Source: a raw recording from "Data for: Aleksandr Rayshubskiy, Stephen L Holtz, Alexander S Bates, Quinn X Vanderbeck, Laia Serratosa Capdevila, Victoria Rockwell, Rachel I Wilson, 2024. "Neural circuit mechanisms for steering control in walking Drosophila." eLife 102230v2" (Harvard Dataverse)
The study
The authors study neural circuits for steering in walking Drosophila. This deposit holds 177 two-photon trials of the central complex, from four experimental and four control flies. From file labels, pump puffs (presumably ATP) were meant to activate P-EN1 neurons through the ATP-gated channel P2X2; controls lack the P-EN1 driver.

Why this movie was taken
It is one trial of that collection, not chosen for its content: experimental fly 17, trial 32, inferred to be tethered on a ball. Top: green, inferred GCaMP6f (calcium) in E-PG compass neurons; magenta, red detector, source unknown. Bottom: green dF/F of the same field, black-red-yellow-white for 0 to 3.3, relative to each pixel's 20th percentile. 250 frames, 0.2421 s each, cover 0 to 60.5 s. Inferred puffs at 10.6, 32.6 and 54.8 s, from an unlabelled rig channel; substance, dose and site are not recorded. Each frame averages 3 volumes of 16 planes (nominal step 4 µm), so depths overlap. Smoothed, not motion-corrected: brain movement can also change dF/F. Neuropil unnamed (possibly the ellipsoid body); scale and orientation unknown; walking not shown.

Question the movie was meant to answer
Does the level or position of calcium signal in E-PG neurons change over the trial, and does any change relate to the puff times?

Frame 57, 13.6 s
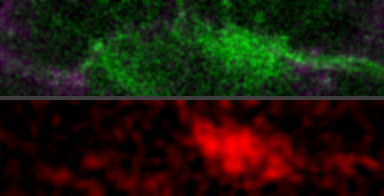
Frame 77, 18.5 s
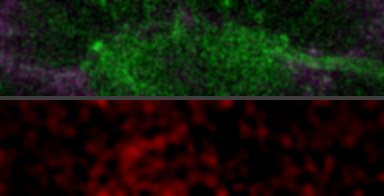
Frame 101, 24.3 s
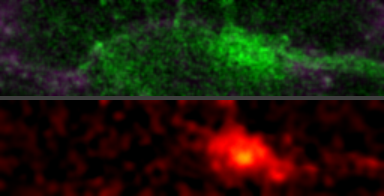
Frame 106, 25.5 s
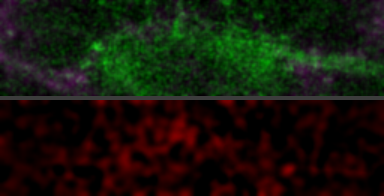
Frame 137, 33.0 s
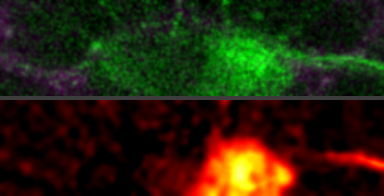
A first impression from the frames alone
E-PG activity re-ignites in the flank and climbs repeatedly in one direction, like a sawtooth, long after the puff. The notes record that after puff 2 the flank goes almost dark and then rebuilds with no new puff. It peaks at about 2.1 (36.8 s), 1.5 (39.6-40.1 s), 1.4 (44.6 s), 0.8-1 (46.7 s) and 0.6-0.7 (49.3-50.1 s). The first three of these climb toward the top as they fade (37.9, 41.3 and 45.2 s). Puff 1 is followed by similar cycles. The bump fades near the top and restarts low, with no equally strong passage through the opposite half. That fits neither passive washout nor a simple full rotation. Inference: the circuit may return toward a stored heading and be pulled back to the puffed site by lingering P-EN1 excitation, or the fly may make repeated turns in one direction. A decaying series of resets would be unusual for a compass. The 24 s bump slides the opposite way, down the flank, so climbing is not simply how this tissue always behaves.

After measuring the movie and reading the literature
Fly compass re-brightens and wanders after a puff
In one recording, the fly's internal compass signal dimmed and re-brightened five times on the same side of a ring-shaped brain area after a single puff, often drifting toward the top, but it also drifted back, and a control fly also shows repeated brightening, so a one-way sawtooth caused by the puff is not shown.

Whether the fly was turning, and whether P-EN1 stayed active, cannot be tested here: the files hold no ball data and no P-EN1 imaging. The cause of what follows is inferred.

E-PG neurons carry the fly's heading as a bump of activity around a ring, and P-EN1 neurons push that bump. Each puff in this trial lights the right flank strongly. The question was whether activity then re-ignites and climbs one way, like a sawtooth.

The re-ignition is real. After puff 2 the flank peaks five more times, from 1.32 at 36.8 s down to 0.29 at 49.4 s, against a quiet SD of 0.075. Brain motion was under one pixel and the red signal was flat.

The one-way climb is only partly there. Seven of nine moving events drift toward the top (p = 0.18), and steps run 36 up to 21 down (p = 0.06). Two of three claimed climbs after puff 2 survive a second method. In three intervals the centre of activity moves back down while still visible; a slide and a reset fit about equally well. Ordered decay appears after one of two testable puffs. Each frame averages overlapping depths of an oblique ring whose lower part is cut off, so some apparent climbing could come from projection, and full laps could be missed.

No repeating series of climbs appeared in four other usable movies. Re-brightening at one site was clear in two. One is the single control fly opened, which lacks the P-EN1 driver: 12 peaks, median gap 5.0 s, not locked to its puffs. It shows that re-brightening does not require that driver, but its bumps have no upward bias, so it does not account for the climbing. The other, fly 19, re-brightens eight times over 24 s with no consistent direction.

Evidence against an ordinary reading should be kept in view. The flank signal here falls with time since the puff (0.44, 0.21, 0.11), and two other experimental movies are also highest soon after puffs. A lasting local bias is possible.

The source paper reports jumps to a fixed site, returns in 40% of trials and spontaneous bump movement. It discarded trials that faded or did not return. Bump strength is known to vary with turning speed. What remains new is one trial's run of re-brightenings and drifts.

The best reading, at about 65%, is a displaced bump that wanders with varying brightness. Ball rotation would decide.

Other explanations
1. Lasting gain or P-EN1 excitation at the puffed site, pulling the bump back (about 15%). For: ordered decay after puff 2; post-puff elevation in 3 of 4 experimental movies including this one. Against: ordered decay in 1 of 2 puffs; 24.2 s exceeds 15-20 s; 0 of 4 other movies repeat the series. P-EN1 was not imaged.

2. Hunting around a stored heading (about 10%). For: compensatory returns are reported in the paper; motion is to and fro with an upward bias. Against: pre-puff bump too faint to locate a goal. Untested without ball data.

3. Repeated turns in one direction, full laps (about 5%). For: 7 of 9 events go up; 1 weak left-half passage. Against: reversals, and no clear left-half passage after puff 2. Lower ring out of field, so not excluded.

4. Motion, projection or display effect (about 5%). Re-brightening itself is not explained: shifts below 1 px, steady red signal. Climbing could be partly projection: 3 volumes of 16 overlapping planes are averaged in an oblique view, so wedges at different depths fading at different rates could mimic a slide.

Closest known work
Nearest: PMC12279373 (opened; source paper). Same: same experiment, jump to a fixed site, movement away or back, spontaneous movement in controls. Left as new: several re-brightenings and drifts after one puff, in one trial; the paper analyses one return and discards faded trials.

PMC5440168 (Turner-Evans 2017; opened, passages). Same: E-PG bump follows turns, drifts in darkness, amplitude varies with angular velocity. Differs: no P-EN puff, no post-stimulus sequence.

PMC10881393 (Nature 2024; opened, passages). Same: after an imposed heading shift flies make a corrective turn. Differs: visual bar jump, single correction.

PMC10881397 (Nature 2024; opened, passages). Same: ATP/P2X2 in the bridge; overshoot of a goal discussed. Differs: stimulates PFL2 cells, not P-EN1.

Green et al. 2019, cited by the source paper for the method, was not found by my searches and not opened.

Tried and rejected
- Brain motion, focus, bleaching as cause of re-brightening: rejected.
- Claim that all strong departures go up: dropped; 24 s goes down by whole-event fit, and the 44.3 s climb and 24 s descent both fail in fade-only fits.
- Cross-fade versus slide at 3 reversals: undecided.
- Full-lap test: right-to-top correlation peaks at 0.35 at 0.7 s lag; right-to-left negative at every lag to 1.9 s.
- Left half hidden by its dF/F baseline: raw green also shows it weak but not absent.
- Puff-free comparison: fly19_trial11 unusable; fly19_trial32 and fly02_trial13 not opened, limit reached.
- Alignment with walking: impossible, no ball data.
- Sector-maximum peak finding misses weaker peaks; its main-movie median gap (5.7 s) includes a pre-puff event, so it is not a clean match for the control's 5.0 s. By the flank trace, puff 2 gaps are 1.9-4.4 s, shorter than the control's median.
- Some a check fits on faint signal (main 6.5, 14.5 and 37.8 s, slopes above 70 deg/s) were judged unreliable and not used.

